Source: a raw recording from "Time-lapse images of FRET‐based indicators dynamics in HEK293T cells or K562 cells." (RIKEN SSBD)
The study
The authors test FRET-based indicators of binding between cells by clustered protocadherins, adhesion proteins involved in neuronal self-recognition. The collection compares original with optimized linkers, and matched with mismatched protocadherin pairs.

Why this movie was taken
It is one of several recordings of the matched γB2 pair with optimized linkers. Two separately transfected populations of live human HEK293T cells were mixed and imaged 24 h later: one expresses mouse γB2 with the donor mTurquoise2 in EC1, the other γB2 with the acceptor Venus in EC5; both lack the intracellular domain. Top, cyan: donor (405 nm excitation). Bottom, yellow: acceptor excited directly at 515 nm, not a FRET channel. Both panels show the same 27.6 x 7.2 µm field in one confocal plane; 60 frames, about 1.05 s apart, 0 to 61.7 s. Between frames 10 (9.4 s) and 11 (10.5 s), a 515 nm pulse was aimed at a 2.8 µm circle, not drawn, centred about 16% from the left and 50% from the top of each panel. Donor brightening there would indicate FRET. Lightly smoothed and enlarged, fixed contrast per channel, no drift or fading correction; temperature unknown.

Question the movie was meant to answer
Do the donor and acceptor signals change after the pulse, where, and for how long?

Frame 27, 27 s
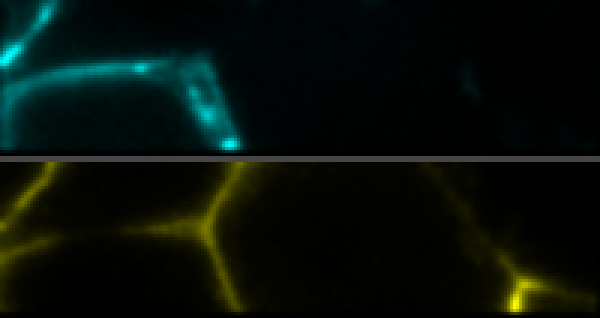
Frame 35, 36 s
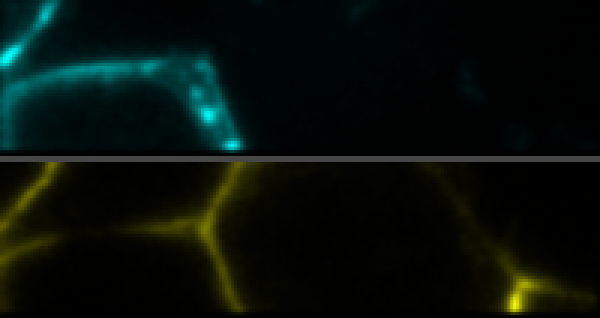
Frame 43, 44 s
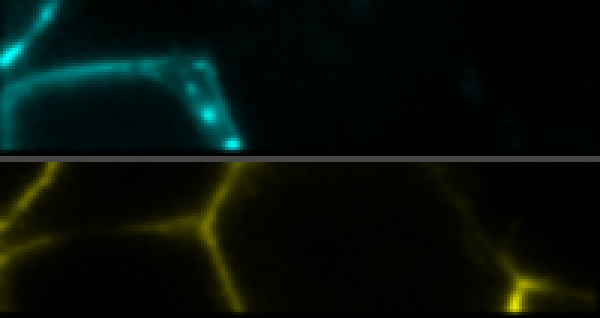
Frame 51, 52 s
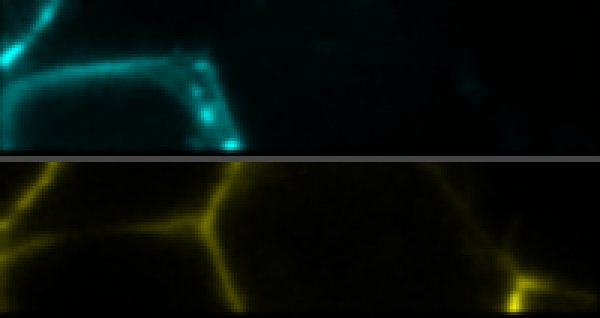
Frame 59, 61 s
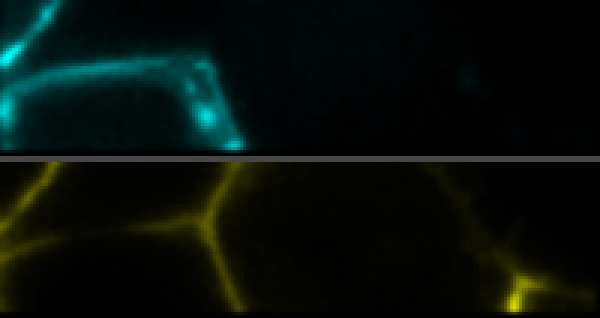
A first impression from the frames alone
The late easing of the donor rise may be donor fading that is masked at the unbleached contact, not requenching. By the notes' measurements, donor at the target eases from about 31% to 24% above baseline, a loss of roughly 5% of its total light, with no measurable Venus return. Donor at a nearby unbleached contact holds level. The notes offered donor exchange as one cause, but under pure FRET a donor swapping into a stretch of bleached Venus would also be unquenched, so exchange at constant density should not dim the stretch. Alternatively, both places lose about 5% of donor to imaging, and at the unbleached contact this is hidden because its Venus also fades and slowly releases donor from quenching. Steady donor at a contact whose Venus is fading would then be two cancelling effects, and the unquenched state would be even more stable than reported. If donor exchange does cause the easing, that would instead point to a light-altered donor being diluted.

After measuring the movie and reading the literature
Late donor dimming not explained by general fading
After the yellow partner dye was bleached, the blue donor brightened and then dimmed by about 5% in this one cell contact, but none of four comparable recordings lost more than about 1% of its donor light, so dye fading alone is unlikely to be the main cause, although no donor-only control was available to rule it out.

What could not be tested comes first. No openable movie has a clean donor-only membrane, a donor-only cell or lifetimes, and doses per movie are unknown. The cause of the easing is therefore inferred.

The easing is seen. Donor at the target rises about 30%, then loses 4-7% depending on the band, while residual Venus stays flat. Returning live Venus is not requenching it.

General donor fading is an unlikely main cause. The main target is level for about 20 frames after the pulse and only then falls. In the same ±12 px band, 0 of 4 usable other targets lose more than 1%, and none does after background subtraction. In a narrow band one of the four, 190220_07, appears to lose 5.8%, but that vanishes with background subtraction: there it is spreading. In the main movie spreading is not enough, since the background-subtracted loss is 7.0%. Wide raw bands show no loss, but they take in rising haze. I infer net donor loss or a tilt out of the plane at this contact, plus 0-3% fading; a single confocal plane cannot separate these.

Several measurements go the other way. Late slopes are mildly negative at three of the four other targets, and two targets rise early, which could hide fading. A donor interior in 190220_07 falls 4.5%, and the unbleached stretch there implies 5% donor loss. I therefore leave the fading account at about 20%.

The second half of the finding is better supported. Over the post-pulse minute, unbleached contacts lose about 10-19 points of Venus, and donor there rises in 4 of 5 movies, in 3 of 5 after background subtraction. Only 190222_07 is strong: three stretches rise 8.5-10.1%, with r of -0.96 and -0.98 in the two tested. 190220_07 is flat. So a steady unbleached contact is not a neutral fading reference in this assay. That real fading is being cancelled in the main movie is not shown: the implied loss is 2.2% with a linear model and none with a spatial calibration, and this contact is contaminated by brightening neighbours.

The principle is known. mTurquoise2 tandems brighten as their acceptor bleaches while unfused mTurquoise2 falls (PMC5607329), and correction for donor fading is standard advice (PMC2571114). Only the case, between cells at γB2 contacts, is left. The source paper (PMC8593154) says it plots both signals in Fig. 2d, which could not be seen here, and takes FRET from the first 10 post-pulse frames, before this easing.

Deciding tests: donor-only contacts at the same 405 nm dose, a focus lock, or donor lifetime.

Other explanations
1. Steady 405 nm donor fading of about 5%, masked at the unbleached contact (the finding). About 20%.
For: the linear model implies -2.2% at the main unbleached contact and -4.1 ± 1.3% at its target; the 190220_07 unbleached stretch implies -5% and one 190222_07 stretch -2.2%. A 190220_07 donor interior falls 4.5%. Late slopes are mildly negative in 3 of 4 other targets.
Against: no fall for 20 frames after the main pulse; 0 of 4 other targets lose more than 1% in the ±12 px band. The other linear estimates are -0.1, -0.2, +0.3 and -0.1%.

2. Requenching by returning Venus. About 5%. Target Venus is flat (0.152 to 0.145). Some resupply may hide under imaging fade, but only live Venus quenches.

3. Light-altered donor or Venus photoproduct that is diluted or decays. About 5%. Not tested: donor-only and Venus-only pulses are not in the openable set. Absence of an equal loss at 4 other targets speaks against it.

4. Net donor loss by exchange or vesicle traffic alone. About 15%. Vesicles move on this contact; no donor influx or efflux was measured.

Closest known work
Nearest: PMC5607329 (opened, passages): in mTurquoise2-acceptor tandems donor rises as the acceptor bleaches under imaging, while unfused mTurquoise2 falls; the same masking principle. It differs in being intramolecular, with 420 nm light for 900 s. What is left as new is only its appearance between cells at γB2 contacts.
PMC2571114 (opened, passages): acceptor-bleaching FRET needs correction for donor fading and acceptor photoproduct. No late time course.
PMC3072413 (opened, passages): cyan proteins brighten 10-15% after YFP-excitation light without YFP; CFP and Cerulean, not mTurquoise2. Relevant to rival 3.
PMC8593154 (opened): the source paper; same assay, no discussion of the easing found.
PMC3415426 (abstract only): fading during FRAP imaging must be modelled.

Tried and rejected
My first reading, that spreading of the ridge explains most of the main easing: background-subtracted loss is -7.0%, so it was withdrawn for the main movie; it fits 190220_07 (-5.8% narrow, +0.1% background-subtracted). Bottom-left edge membrane as donor-only control: vesicle arrival and a Venus tail. Donor-cell interiors: moving, partly saturated vesicles, from -4.5% to rises. Gaussian fits and background subtraction at the main unbleached contact: spoiled by the neighbouring bright contact. First ridge fit for the main movie failed and was redone. 190220_04: drift.

Processing: files are display movies, smoothed by 0.8 raw pixel, enlarged 3x, with fixed linear contrast and one plane. Fixed scaling cannot make a time-dependent easing and the analysed bands are almost unsaturated. A single plane can turn tilt or z-drift into an apparent loss, and that was not testable. No averaging was done before the measurements, but the size of the loss depends on the band chosen.

